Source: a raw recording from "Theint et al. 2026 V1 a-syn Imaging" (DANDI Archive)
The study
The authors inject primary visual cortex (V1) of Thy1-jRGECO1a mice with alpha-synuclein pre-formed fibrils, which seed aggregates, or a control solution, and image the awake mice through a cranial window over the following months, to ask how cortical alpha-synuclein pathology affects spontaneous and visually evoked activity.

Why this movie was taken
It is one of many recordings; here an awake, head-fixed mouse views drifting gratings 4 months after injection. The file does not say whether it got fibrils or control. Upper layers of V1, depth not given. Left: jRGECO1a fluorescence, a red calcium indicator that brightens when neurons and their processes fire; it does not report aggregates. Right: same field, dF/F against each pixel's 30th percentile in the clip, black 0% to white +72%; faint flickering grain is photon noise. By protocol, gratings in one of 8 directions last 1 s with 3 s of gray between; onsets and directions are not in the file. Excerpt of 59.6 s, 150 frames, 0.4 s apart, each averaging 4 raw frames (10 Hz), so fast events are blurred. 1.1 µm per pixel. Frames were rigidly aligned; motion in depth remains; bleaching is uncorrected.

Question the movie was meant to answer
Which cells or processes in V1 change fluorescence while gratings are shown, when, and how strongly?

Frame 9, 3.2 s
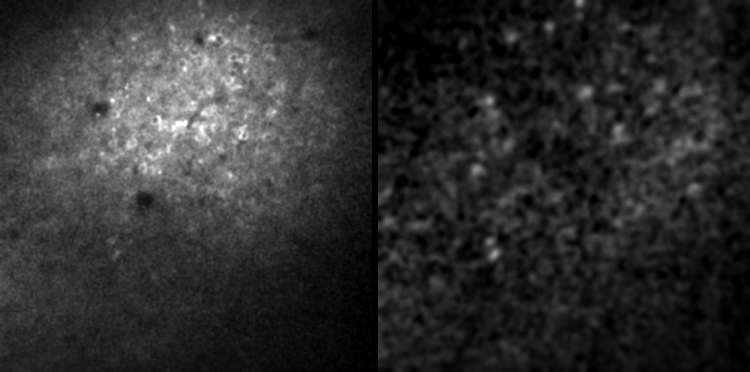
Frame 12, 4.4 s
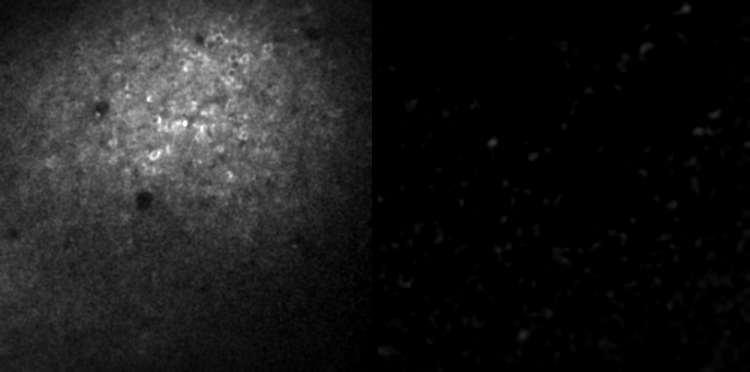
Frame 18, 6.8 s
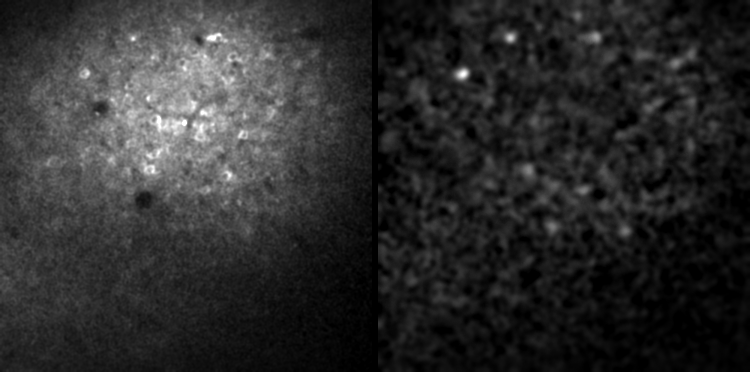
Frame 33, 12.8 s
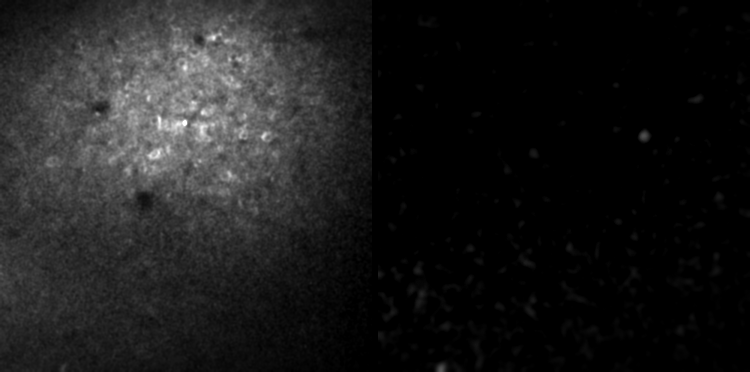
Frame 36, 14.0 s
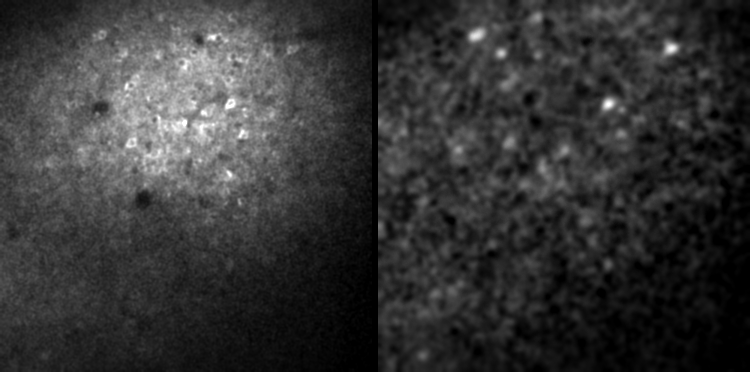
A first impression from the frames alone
Some gap neurons seem to fire at a preferred delay after the grating, not at random in the gap. Seen: strong bursts of the soma above the upper-left vessel begin at 16.8, 25.2, 37.2, 44.8 and 53.2 s. With presumed onset samples at 3.2 s plus multiples of 4 s, each is 1.6-2.0 s after onset, or roughly 0.6-1 s after offset. The burst at 6.8 s is late, and weaker brightening at the same site at 34.0 and 42.4 s also falls outside that slot. The low soma appears at 1.6, 21.6 and about 45.6 s, each 2.4 s after a presumed onset. Bursts occur in only some cycles and do not follow the 32 s repeat. Inference: this could be rebound after suppression, a delayed offset response or sequential firing timed from stimulus end. Chance alignment in a few hand-picked events is a serious alternative.

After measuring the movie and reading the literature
Neurons quiet during gratings, no proven favourite delay
In one imaged patch of mouse visual cortex, 33 of 89 active sites never started an event around the striped patterns and fired only in the gray pauses, but neither of the two cells said to fire at a favourite delay in the pause did so measurably.

First, the limits. Grating onsets and directions, behaviour and the injection are not in the file, and the gray duration never varies, so the cause of any timing, and whether it is anchored to grating offset, cannot be tested here.

The bursts the first reader saw are genuine: 0.6-1.2 dF/F in the soma above the upper-left vessel and 0.3-0.6 in the low soma, with little change around them. The list was a selection. Detection finds twelve event starts in the first and eleven in the second, scattered 1.2-3.6 s after the presumed onset. Neither of the two named cells clusters inside the gap (p=0.40 and 0.60). The reader's eye was not careless: five of the first cell's six largest peaks fall at 1.6-2.4 s. But such alignment is expected (p=0.37), and 14 of 35 comparable cells are as tight.

What holds is when they do not fire. Of 89 sites with at least five events, 33 never start one in the 0-0.8 s window and 25 have at least 70% there, against 3.7 and 4.3 in shuffles. The split survives stricter thresholds and a detector without dead time. Sites chosen on half the cycles keep their class in the other half. Raw fluorescence of gap sites dips around the grating, then recovers to a plateau, although the whole field dips too.

Two facts support the assumed phase: 223 of 1036 events start in one of ten bins, and activity patterns there recur after eight cycles (r=0.47). Gap patterns do not recur (r=-0.13) nor follow the preceding grating pattern, which argues against direction-specific rebound.

Among 48 gap cells a group search for individual delays gives p=0.097; one of five detector variants reaches 0.043. If only a tenth of cells were locked, the test would miss them about half the time or more. A small timed minority therefore stays possible.

Stimulus-avoidance repeats in two of the three other grating movies, one with too few events to judge; spontaneous 969 shows at most a ten-point difference. The exact size depends on the window, and the clear group dip is confined to the main movie. Averaging could blur short delays but could not make two opposite classes of site.

The source paper could not be opened. Stimulus-inhibited neurons that climb back between stimuli are already reported in mouse visual cortex (PMC13496207), and timed gray-period activity in V1 (PMC10849505). This is one more example of a known response class; suppression as its cause is inferred.

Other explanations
1. Cell-specific delay or sequence (about 10%). Against: 0 of 2 named cells; 48 gap cells, best-two-bin share 0.567 vs 0.545, p=0.097. For: one of five detection variants reaches p=0.043 (others 0.09, 0.82, 0.21, 0.11), uncorrected; one of three 2 s windows inside the gap reaches reliability 0.09 vs control maximum 0.074, the others 0.03 and 0.05; removing only the two onset bins leaves 0.138, p<0.001, but includes edges. Power: if 10% of cells were locked the group test would catch it 26-51% of the time, if 30%, 68-98%; single cell at 60-80% locked events, 63-91%. A small minority is not excluded.
2. Direction-specific rebound (about 5%). Grating-window patterns repeat after 8 cycles (r=0.47, p<0.001), gap patterns do not (r=-0.13, p=0.71) nor mirror the preceding grating window (r=-0.09, p=0.80). Direction-independent offset response not excluded.
3. Surround subtraction, detection dead time, double counting, motion (under 5%). Against; no duplicated frames.
4. Wrong stimulus phase (about 5%). Against: 223 of 1036 events start in one bin, 3.2 s mod 4, and that window repeats every 32 s.
5. Arousal or movement entrained by the cycle: untestable here, no behaviour data.

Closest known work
Nearest: PMC13496207 (opened in passages). Awake mice, two-photon, medial visual (PM) and parietal cortex, repeated 0.2 s audiovisual stimuli with gray intervals: stimulus-activated (ramp-down) and stimulus-inhibited (ramp-up) classes, e.g. 17-43% of excitatory visual neurons inhibited; ramping read as relaxation from the evoked state. It cites earlier ramping neurons in V1 and unpublished similar V1 data. Same: two classes, inhibited cells climbing back in gray. Differs: visual gratings only, V1, jRGECO1a, mouse of unknown injection. They do report heterogeneous kinetics that code elapsed time, which our data are too short to test. Left as new: nothing beyond another example.
PMC10849505 (opened in passages): V1 layer 2/3, 800 ms gray periods; a subset active about 300 ms after gray onset and another ramping, with 1500 gray periods against about 15 here.
PMC4537103 (opened in passages): orientation-selective late V1 responses 0.4-2 s after brief flashes, late LFP not evident for flashes over 200 ms; here gratings last 1 s and gap patterns carry no detected direction memory.
PMC12094227 (abstract opening only): ramping between image presentations.
PMC8643497 (opened in passages): alpha-synuclein model; no grating test in the passages seen.

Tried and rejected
Delay of A and B by start time, burst rise, largest bursts and amplitude weighting: none significant. B's own-amplitude shuffle gave p=0.078, the lowest. Whole-group delay: a check p=0.097, five variants in a check, one at 0.043; largest-burst group tests p=0.13-0.82. Label shuffle without the onset bins, p<0.001, set aside because onset and offset edges remain. Preceding-direction dependence. Recording start as stimulus clock: peak phases 3.37, 0.87, 3.84, 0.27 s, rejected. Field matching in mouse 969: correlation peaks 0.06. Spontaneous 969 gave a small odd-even reliability (p=0.006) not kept between halves (p=0.075) and within its control-period range.
Processing: averaging four raw frames cannot create a 4 s phase difference between sites but blurs delays below 0.4 s; the 15-cycle excerpt limits power and makes a few aligned bursts easy to pick; a single plane may include depth motion; sites were not checked one by one to be somata.

